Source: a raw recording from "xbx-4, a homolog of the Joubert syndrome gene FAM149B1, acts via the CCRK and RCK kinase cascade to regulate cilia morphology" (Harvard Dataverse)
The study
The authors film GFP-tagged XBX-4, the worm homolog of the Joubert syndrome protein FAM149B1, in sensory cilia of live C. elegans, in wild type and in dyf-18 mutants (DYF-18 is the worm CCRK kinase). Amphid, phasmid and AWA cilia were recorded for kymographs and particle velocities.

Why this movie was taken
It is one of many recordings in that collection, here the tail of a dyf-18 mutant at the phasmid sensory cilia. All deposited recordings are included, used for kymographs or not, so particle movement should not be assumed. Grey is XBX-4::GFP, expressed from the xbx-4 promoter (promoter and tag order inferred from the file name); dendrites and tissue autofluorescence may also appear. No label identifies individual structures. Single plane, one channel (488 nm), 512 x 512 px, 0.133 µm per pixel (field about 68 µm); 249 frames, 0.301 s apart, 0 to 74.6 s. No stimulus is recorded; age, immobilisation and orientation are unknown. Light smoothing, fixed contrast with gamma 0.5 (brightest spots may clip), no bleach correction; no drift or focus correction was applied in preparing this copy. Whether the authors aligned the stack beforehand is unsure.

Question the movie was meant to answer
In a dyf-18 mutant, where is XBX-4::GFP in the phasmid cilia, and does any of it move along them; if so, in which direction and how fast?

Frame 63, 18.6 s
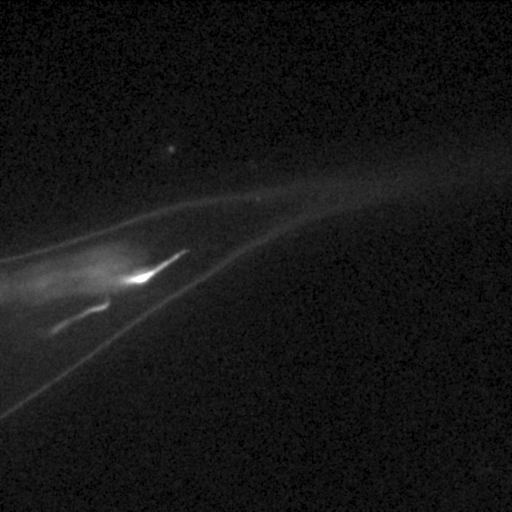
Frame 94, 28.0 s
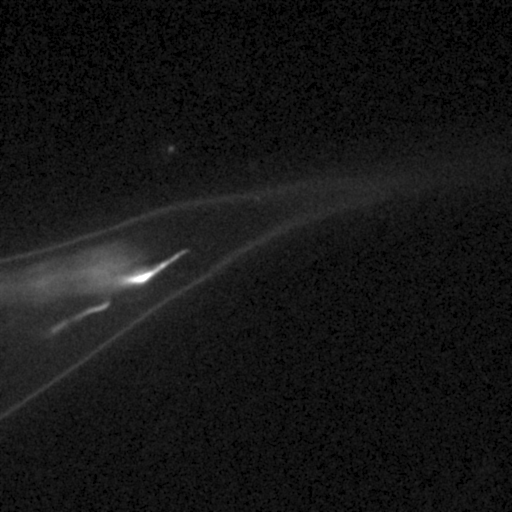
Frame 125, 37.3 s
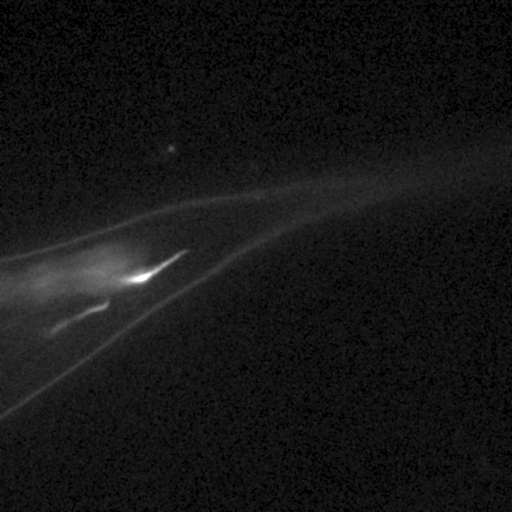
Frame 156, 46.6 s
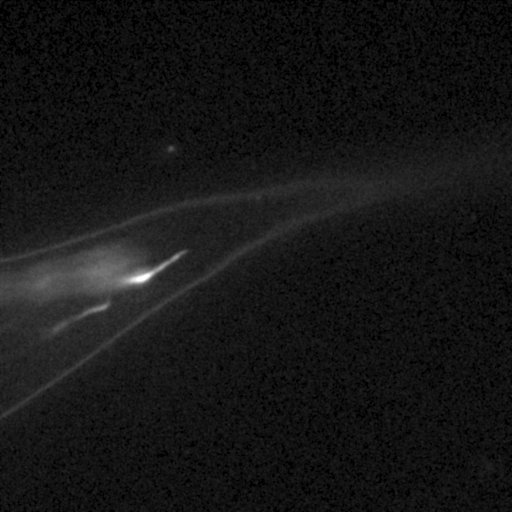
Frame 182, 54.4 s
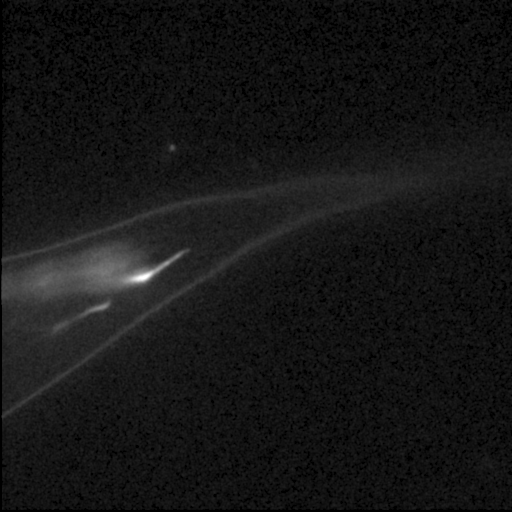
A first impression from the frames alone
XBX-4 clusters travel outward at only 0.1-0.35 µm/s well beyond the transition zone. Seen: successive enrichments advance tipward over many frames. They go from 0.8 to 3.6 µm at 10-18 s (about 0.34 µm/s), from the base to 3.6 µm at about 20-40 s (about 0.17 µm/s), and from 0.8 µm at 42 s to about 4.5 µm by 63-64 s. The base, second process and outside spot stay put, or shift together only late, so drift does not explain these runs. Known: worm IFT normally runs at about 0.5-1.5 µm/s, and comparably slow kinesin-II movement in wild-type phasmids is reported only across about the first 1 µm. Inference: without DYF-18, XBX-4 may ride impaired or repeatedly stalling kinesin-II trains, or it may move by a slow mode separate from bulk IFT. The comparison recordings are too few to assign the slowing to the mutation.

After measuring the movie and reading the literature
Slow outward XBX-4 movement in cilia lacking DYF-18
In 3 of 4 recordings of worm tail cilia lacking the kinase DYF-18, clusters of the Joubert-syndrome protein XBX-4 crept towards the tip at roughly 0.2-0.3 micrometres per second, while two wild-type recordings showed mostly faster movement.

What could not be tested comes first. These files contain no motor or train marker, no rescue and only two wild-type recordings, and the source paper could not be opened. Motor identity and genotype as cause are therefore inference.

Sensory cilia are built by intraflagellar transport: kinesin-2 motors carry trains to the tip and dynein returns them. The first reader reported XBX-4::GFP moving tipward at only 0.1-0.35 um/s in a dyf-18 phasmid cilium. That movement is real. Kymographs show repeated oblique streaks; 5 of 5 tracked ridges go tipward and 4 of 5 fall in that range, the best at 0.31, 0.19 and 0.21 um/s, reaching about 5.7 um beyond the basal maximum. Correlation between positions gives 0.15-0.22 um/s. Drift is under 0.05 um for most of the run, the cuticle shows nothing, and a single plane has no projection to blame.

The movement repeats: 3 of 4 dyf-18 recordings show it, with the fourth unresolved. Both wild-type recordings give faster point estimates, 0.44-0.86 and 0.79-0.86 um/s depending on filter. Slow tracks planted in wild type were recovered, so the weaker slow signal there is informative. But several measurements pull the other way. Slow-filter intervals for the two genotypes touch or overlap; wt_202 has a small slow component; the second process in the main field runs at 0.44 um/s; a few ridges in _152 and _149 are faster; and in the main movie planted fast tracks were barely recovered at 10% amplitude, so faint fast traffic may be hidden. The size of the slowing is thus uncertain, and the first reader was right that the recordings are too few to assign it to the mutation.

The best reading, about 65%, is slowed anterograde transport without DYF-18, XBX-4 being a passenger. Wild-type phasmid kinesin-II moves at about 0.10-0.35 um/s only in its first micrometre (PMC11043347); here that pace extends over about four. Repeated stalling, which the first reader offered, is not supported: the two cleanest tracks are straight (R2 0.99). Speed fell from about 0.3 to 0.16 um/s within a minute, so animal condition or light damage remains possible, though _152 held 0.20-0.29 um/s in 9 of 10 windows.

It is probably not new. The deposit itself includes particle velocities for both genotypes, and titles of unread papers report slower kinesin-2 motors without DYF-5 and CCRK control of kinesin-2. What remains is a modest, control-tested case: XBX-4 keeps moving outward without DYF-18, slowly, well past the base. Two-colour imaging with IFT-B, KAP-1 and OSM-3 would decide the mechanism.

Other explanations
1. Animal condition, immobilisation or light damage rather than genotype (about 20%). For: speed falls with time in the main movie; condition unknown; few recordings. Against: _152 holds 0.20-0.29 um/s in 9 of 10 windows over 117 s (one at 0.09), and wild-type movies of 80-104 s are not slow. Not excluded.
2. A slow XBX-4 mode separate from bulk IFT, or mixed with it (about 10%). For: no co-label; small slow component in wt_202. Against: wild-type XBX-4 moves mostly at IFT-like speed. Needs two-colour imaging; cannot be run here. A weak baseward excess near 1.2 um/s in the main movie (fast filter 0.029, 0.009-0.046) is not significant in any other movie or with the slow filter.
3. Drift, focus or alignment (under 2%). Against: a common shift cannot make oblique streaks; drift small; cuticle clean.
4. Flicker or chance linking (under 2%). Against: shuffled-column null: _152 z 24.5, _149 z 11.6, main z 7.2, and all three exceed the 99% maximum of the null (main 0.225 against 0.156). _170 does not (0.061 against 0.075).
5. Aliasing of frequent fast trains by 0.3 s sampling (under 1%, reasoned not tested): would need a train about every 0.3 s, and wild type with the same sampling reads fast.

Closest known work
Nearest opened: PMC11043347, by passages. Wild-type phasmid kinesin-II at about 0.10-0.35 um/s across the first ~1 um, then faster. Same: speed range and cilium type. Differs: wild type, motor not XBX-4, slow zone only proximal. Left as new relative to it: XBX-4 at that pace over about 4 um in dyf-18.
Closer by title but not readable: PMC8692433 (source; tried), which by its record quantifies these particles; PMC1855366 (Burghoorn 2007; tried), title 'Mutation of the MAP kinase DYF-5 affects docking and undocking of kinesin-2 motors and reduces their speed in the cilia of C. elegans': same slowing after loss of the kinase below DYF-18, differs in gene and cargo; Yi, Xie & Ou 2018, Traffic (no PMC id found; title), on MAK and CCRK regulating kinesin-2 motility in worm cilia: same kinase class, cargo differs; PMC12020746 (tried).
Also opened by passages: PMC9391949 (DYF-18 upstream of DYF-5, no XBX-4 speeds seen); PMC13126320 (xbx-4 behaviour, no movement data seen); PMC12158429 (suggests DYF-5/DYF-18 may restrain OSM-3 at the tip); PMC11217292 (dyf-5 suppresses hyperactive OSM-3); PMC10200814 (other mutants raise IFT speed). PMC3555793 read whole (MAK/MRK/MOK and IFT speed in mouse cells).

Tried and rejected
- 'About a third of wild-type speed' (my earlier wording): withdrawn. The ratio runs from roughly 0.2 to 0.6 with filter and movie.
- Normal-speed baseward movement in dyf-18: only in the main movie with one filter; not claimed.
- Comparing ridge medians between genotypes: rejected, because linker settings differed and wild-type output included impossible speeds with R2 near zero and 1 of 18 and 4 of 33 negative speeds.
- wild-type correlation at spacings of 1.2-1.5 um peaks at 0.11-0.29 um/s in places, with coefficients of only about 0.05; treated as weak, but it does not support the fast reading.
- Symmetric high scores above 1.4 um/s in both directions (for example _149) are treated as whole-shaft flicker.
- A check gave undefined scores for the second process and cuticle; replaced by checks.
- Brightness jumps in _152, _149 and _170 made horizontal bands until normalised. _149 frames are means of 3 raw frames (0.3 s), far shorter than its ~10 s track.

